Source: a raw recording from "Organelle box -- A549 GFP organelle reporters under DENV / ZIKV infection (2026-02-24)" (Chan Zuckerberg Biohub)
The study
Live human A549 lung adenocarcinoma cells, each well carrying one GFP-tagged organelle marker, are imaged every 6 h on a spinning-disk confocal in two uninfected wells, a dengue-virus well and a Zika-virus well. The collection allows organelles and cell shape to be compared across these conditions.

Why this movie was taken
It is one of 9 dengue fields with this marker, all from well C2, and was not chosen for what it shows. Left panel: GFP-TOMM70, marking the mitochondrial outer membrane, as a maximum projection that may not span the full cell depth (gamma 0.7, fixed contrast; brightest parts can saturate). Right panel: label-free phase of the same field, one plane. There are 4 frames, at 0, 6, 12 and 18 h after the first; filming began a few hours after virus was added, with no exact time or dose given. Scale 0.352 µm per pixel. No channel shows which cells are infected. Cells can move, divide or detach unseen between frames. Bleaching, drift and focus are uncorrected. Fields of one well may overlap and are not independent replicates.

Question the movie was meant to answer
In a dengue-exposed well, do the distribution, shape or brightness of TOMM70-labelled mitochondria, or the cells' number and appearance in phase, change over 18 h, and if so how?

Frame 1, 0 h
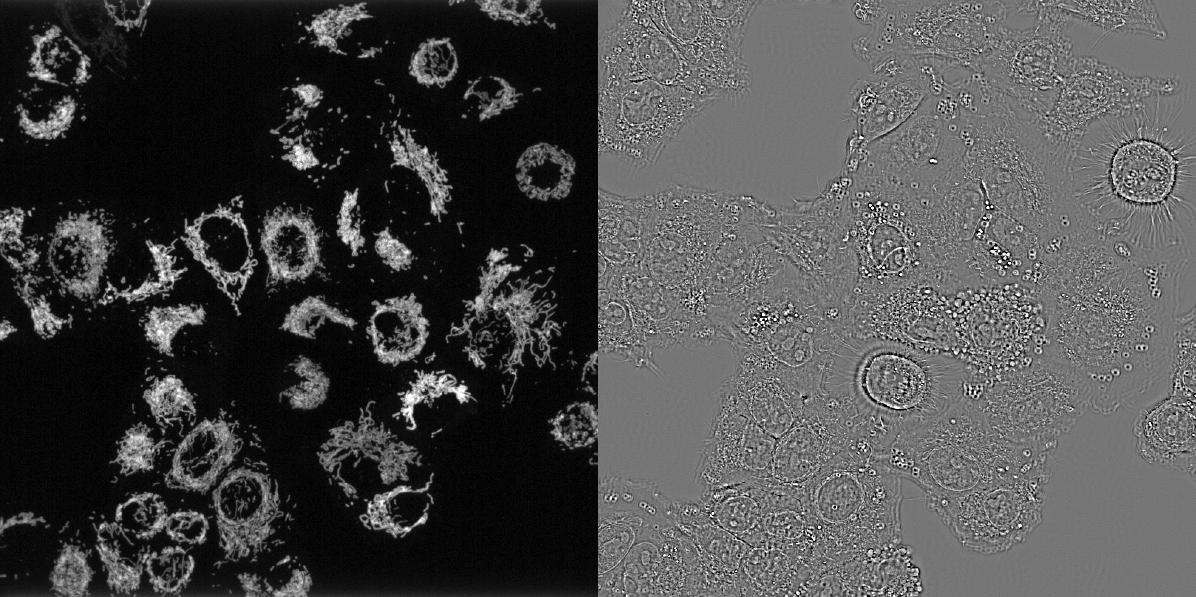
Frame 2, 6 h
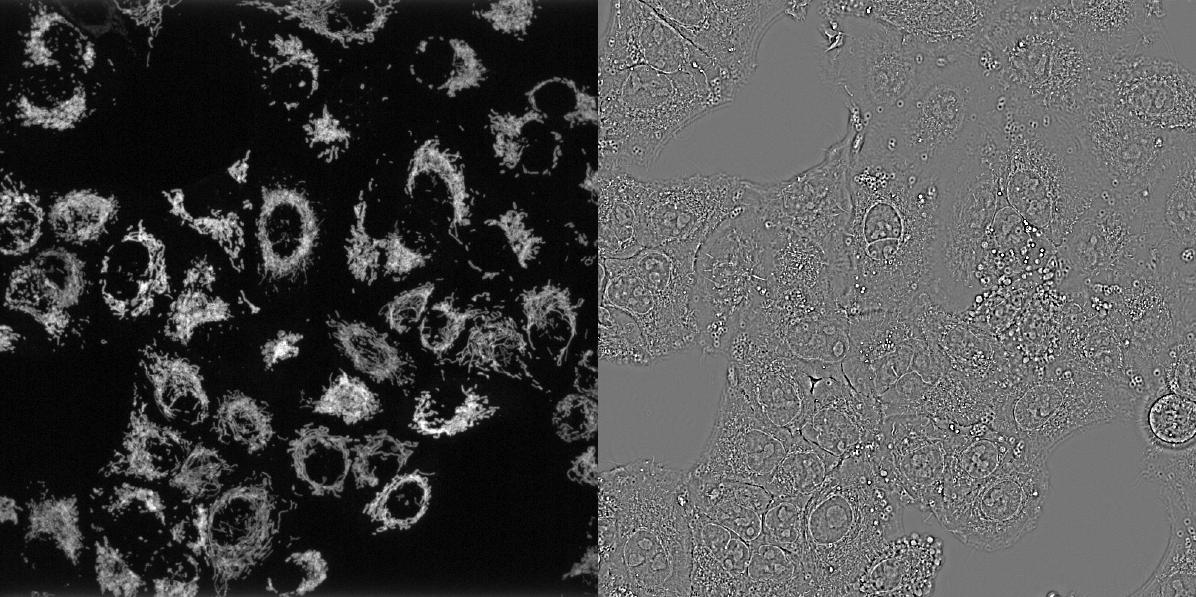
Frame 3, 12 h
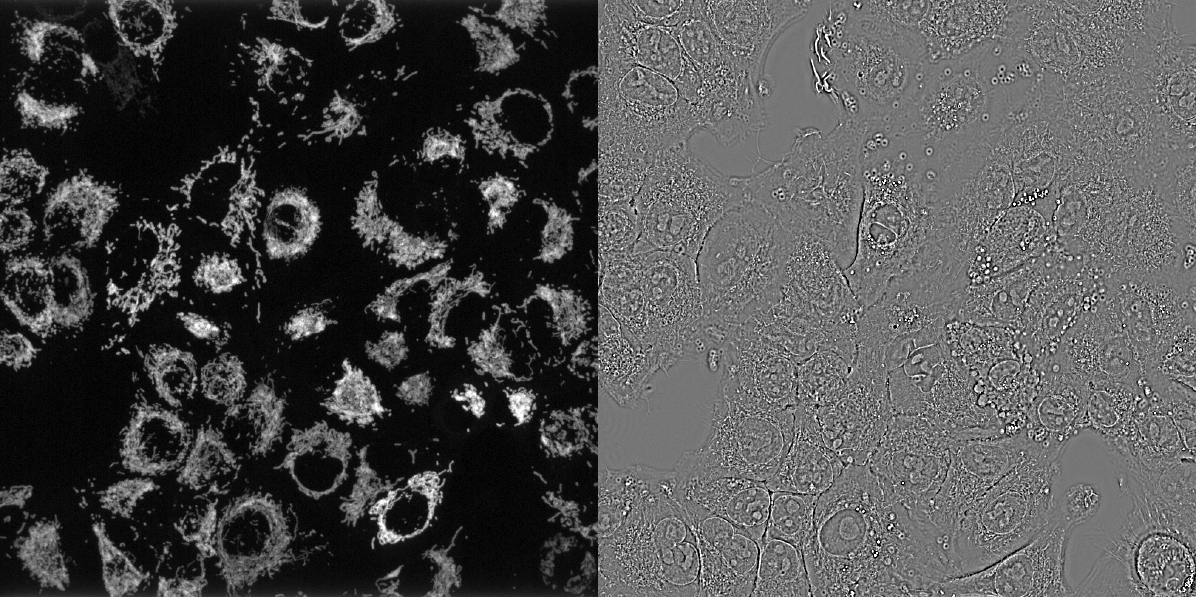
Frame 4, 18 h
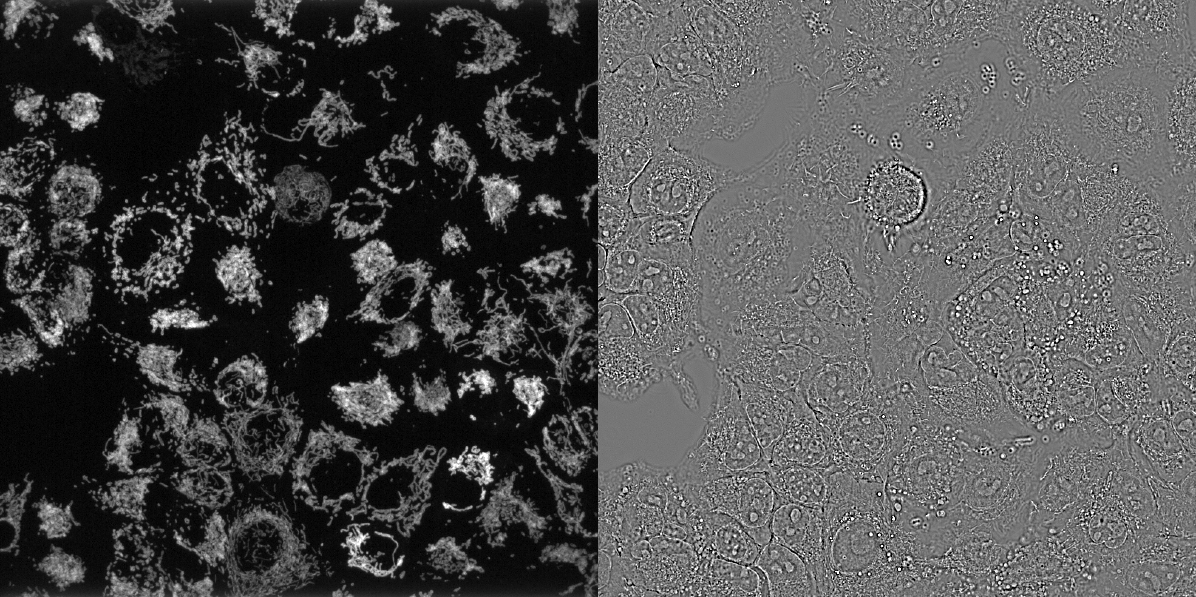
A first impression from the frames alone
Partitioned nuclear compartment persists for 12 h, gains a mitochondrial strand along the partition, then the cell rounds. Frames: phase shows an unusually sharp oval outline divided in two at 0, 6 and 12 h. At 12 h a mitochondrial strand crosses the TOMM70 ring along the partition, and at 18 h a rounded cell occupies almost the same spot. Inference: mitochondria cannot cross an intact nucleus, so the strand needs cytoplasm between two nuclei or lobes, or a position above or below them in the projection. A binucleate cell is the simplest reading. A deep nuclear fold or a cell engulfed by another (entosis) would also give a sharp, divided outline. If it is binucleate and entering mitosis, its division could be multipolar. Identity at 18 h is likely but not certain.

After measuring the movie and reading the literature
Two-part nucleus with mitochondria along its dividing line
One cell in a dengue-exposed well looks as if it has two unequal nuclei pressed together for at least 12 hours, with mitochondria along the boundary at 6 and 12 but not 0 hours; a rounded cell stands close by at 18 hours, but touching nuclei also occur in uninfected wells, so this is probably ordinary.

This concerns one cell. What cannot be tested comes first: no DNA, lamin, membrane or depth signal is available, so two nuclei, two deep lobes and a strand lying over them cannot be finally separated, and infection is unmarked.

Seen: at 0, 6 and 12 h (3 of 3 frames) phase shows a sharp oval nuclear outline crossed by a complete curved line. Both parts hold nucleolus-like bodies. They are unequal, about 117/57, 140/57 and 79/45 µm² from hand-drawn outlines in one plane. The line turns by about 60° over 12 h. One mitochondrial ring surrounds both parts.

The first reader dated the strand to 12 h. TOMM70 already follows the line at 6 h, weakly and with gaps (33 on the line, 8-9 beside it), and strongly at 12 h (61 against 10-23); at 0 h there is no ridge (28 against 16-28). A first null that could fall on the bright ring was only marginal (4-5 % at 6 and 12 h; 82 % at 0 h). Restricted to the nuclear hole, random lines match in at most 0.4 % at 6 and 12 h, but in about a third at 0 h. These tests are post hoc on a selected cell.

Could processing produce it? The phase line is in single-plane data and is not made by projection. The apparent position of the strand inside the nuclear hole could be: a maximum projection flattens mitochondria above or below onto the line. Another cell at 18 h shows a strand across its hole without a visible partition. Saturation is not the cause (1 pixel).

Best explanation: a binucleate cell with nuclei pressed together and mitochondria along the cleft (about 70 % for two nuclei). A deeply folded nucleus remains the main rival; the unequal sizes favour it somewhat. A cell within a cell is unlikely, though TOMM70 inside the small part was slightly higher than in the large part at 0 h.

Nothing ties this to dengue: touching nuclear profiles appear in 3 of 3 uninfected fields and the one Zika field. In 0 of 3 traced comparison partitions did mitochondria form a centred ridge; one is probably a border between cells. The lining is therefore a single case.

At 18 h a rounded cell stands about 10 µm away, probably the same cell. No chromosome figure is visible, so mitosis and multipolar division are not shown.

The record has no paper and no such result. The nearest opened paper, PMC5355243, establishes binucleate cells and their bipolar or multipolar divisions; PMC6199859 shows polynucleated A549 after staurosporine. Only the mitochondrial lining was not found in print, after a limited search. The archive's 3D phase and virtual nuclear stain are the next check.

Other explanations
1. One nucleus with a deep fold or cleft (about 15-20 %). For: unequal parts, continuous outer contour. Against: the septum spans the whole nucleus in 3 of 3 frames. Not excluded.
2. Strand merely above or below the nucleus, made to look internal by the maximum projection (about 25 %; compatible with either nuclear reading). For: mitochondria project over the nuclear hole at 0 h off the septum, and another cell at 18 h has a straight strand across its hole with no visible partition. Against: ridge on the phase line at both 6 and 12 h (0-0.4 % of within-hole random lines). A groove on the surface between two nuclei could also hold the strand.
3. Entosis or cell-in-cell (under 5 %). Against: no cytoplasmic rim or vacuole visible round the small part; TOMM70 inside it is low at 6 and 12 h (0.023, 0.047 versus 0.023, 0.079 in the large part). At 0 h it was higher than in the large part (0.109 vs 0.075), which counts mildly for this rival.
4. Two overlapping or neighbouring cells (about 5 %). For: a sharp line in uninfected2_8 seems to separate two cells. Against: here one ring encloses both parts and no cell border reaches out.
5. Dengue effect: no support; infection unmarked, touching nuclei in 3 of 3 uninfected fields.
6. The 18 h rounded cell came from elsewhere (about 20 %); 6 h gap.

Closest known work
Nearest opened: PMC5355243 (passages): live imaging shows binucleate cells arise mainly by cytokinesis failure, occur in untreated cultures (0.92 % of HBEC and 7.19 % of MeT5A mononucleated cells became binucleate), and later divide bipolarly or multipolarly. Same: binucleate human cells followed towards a next division. Differs: other lines, asbestos, chromosome readout; the passages read do not treat mitochondria.
PMC6199859 (opened, passages): polynucleated A549 giant cells seen by DAPI after staurosporine, in treated but not untreated cultures. Same line; differs in cause, no mitochondrial readout in the passages read.
PMC9243388 (search opening only): review of nuclear invaginations and folds, relevant to rival 1.
PMC4910772 (search opening only): live-imaged binucleation in MDA-435.
Left as new: only the mitochondrial lining of the boundary, in one cell. Checks returned no paper on it; a check was refused (search limit), so the search is limited.

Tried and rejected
Whole-frame phase correlation gave large inconsistent shifts; not used. Panel offset first taken as 599, corrected to 598. Rounded-cell centres wrong in a check, corrected for the two 0 h cells in a check. Alternative 18 h identity (cell with a strand across its hole) checked: no partition in phase. Comparison partitions in a check were partly misplaced; repeated with snapping, one of four discarded as mistraced. The ring-inclusive null was replaced by a within-hole null; both reported. Pair frequency per condition not counted.

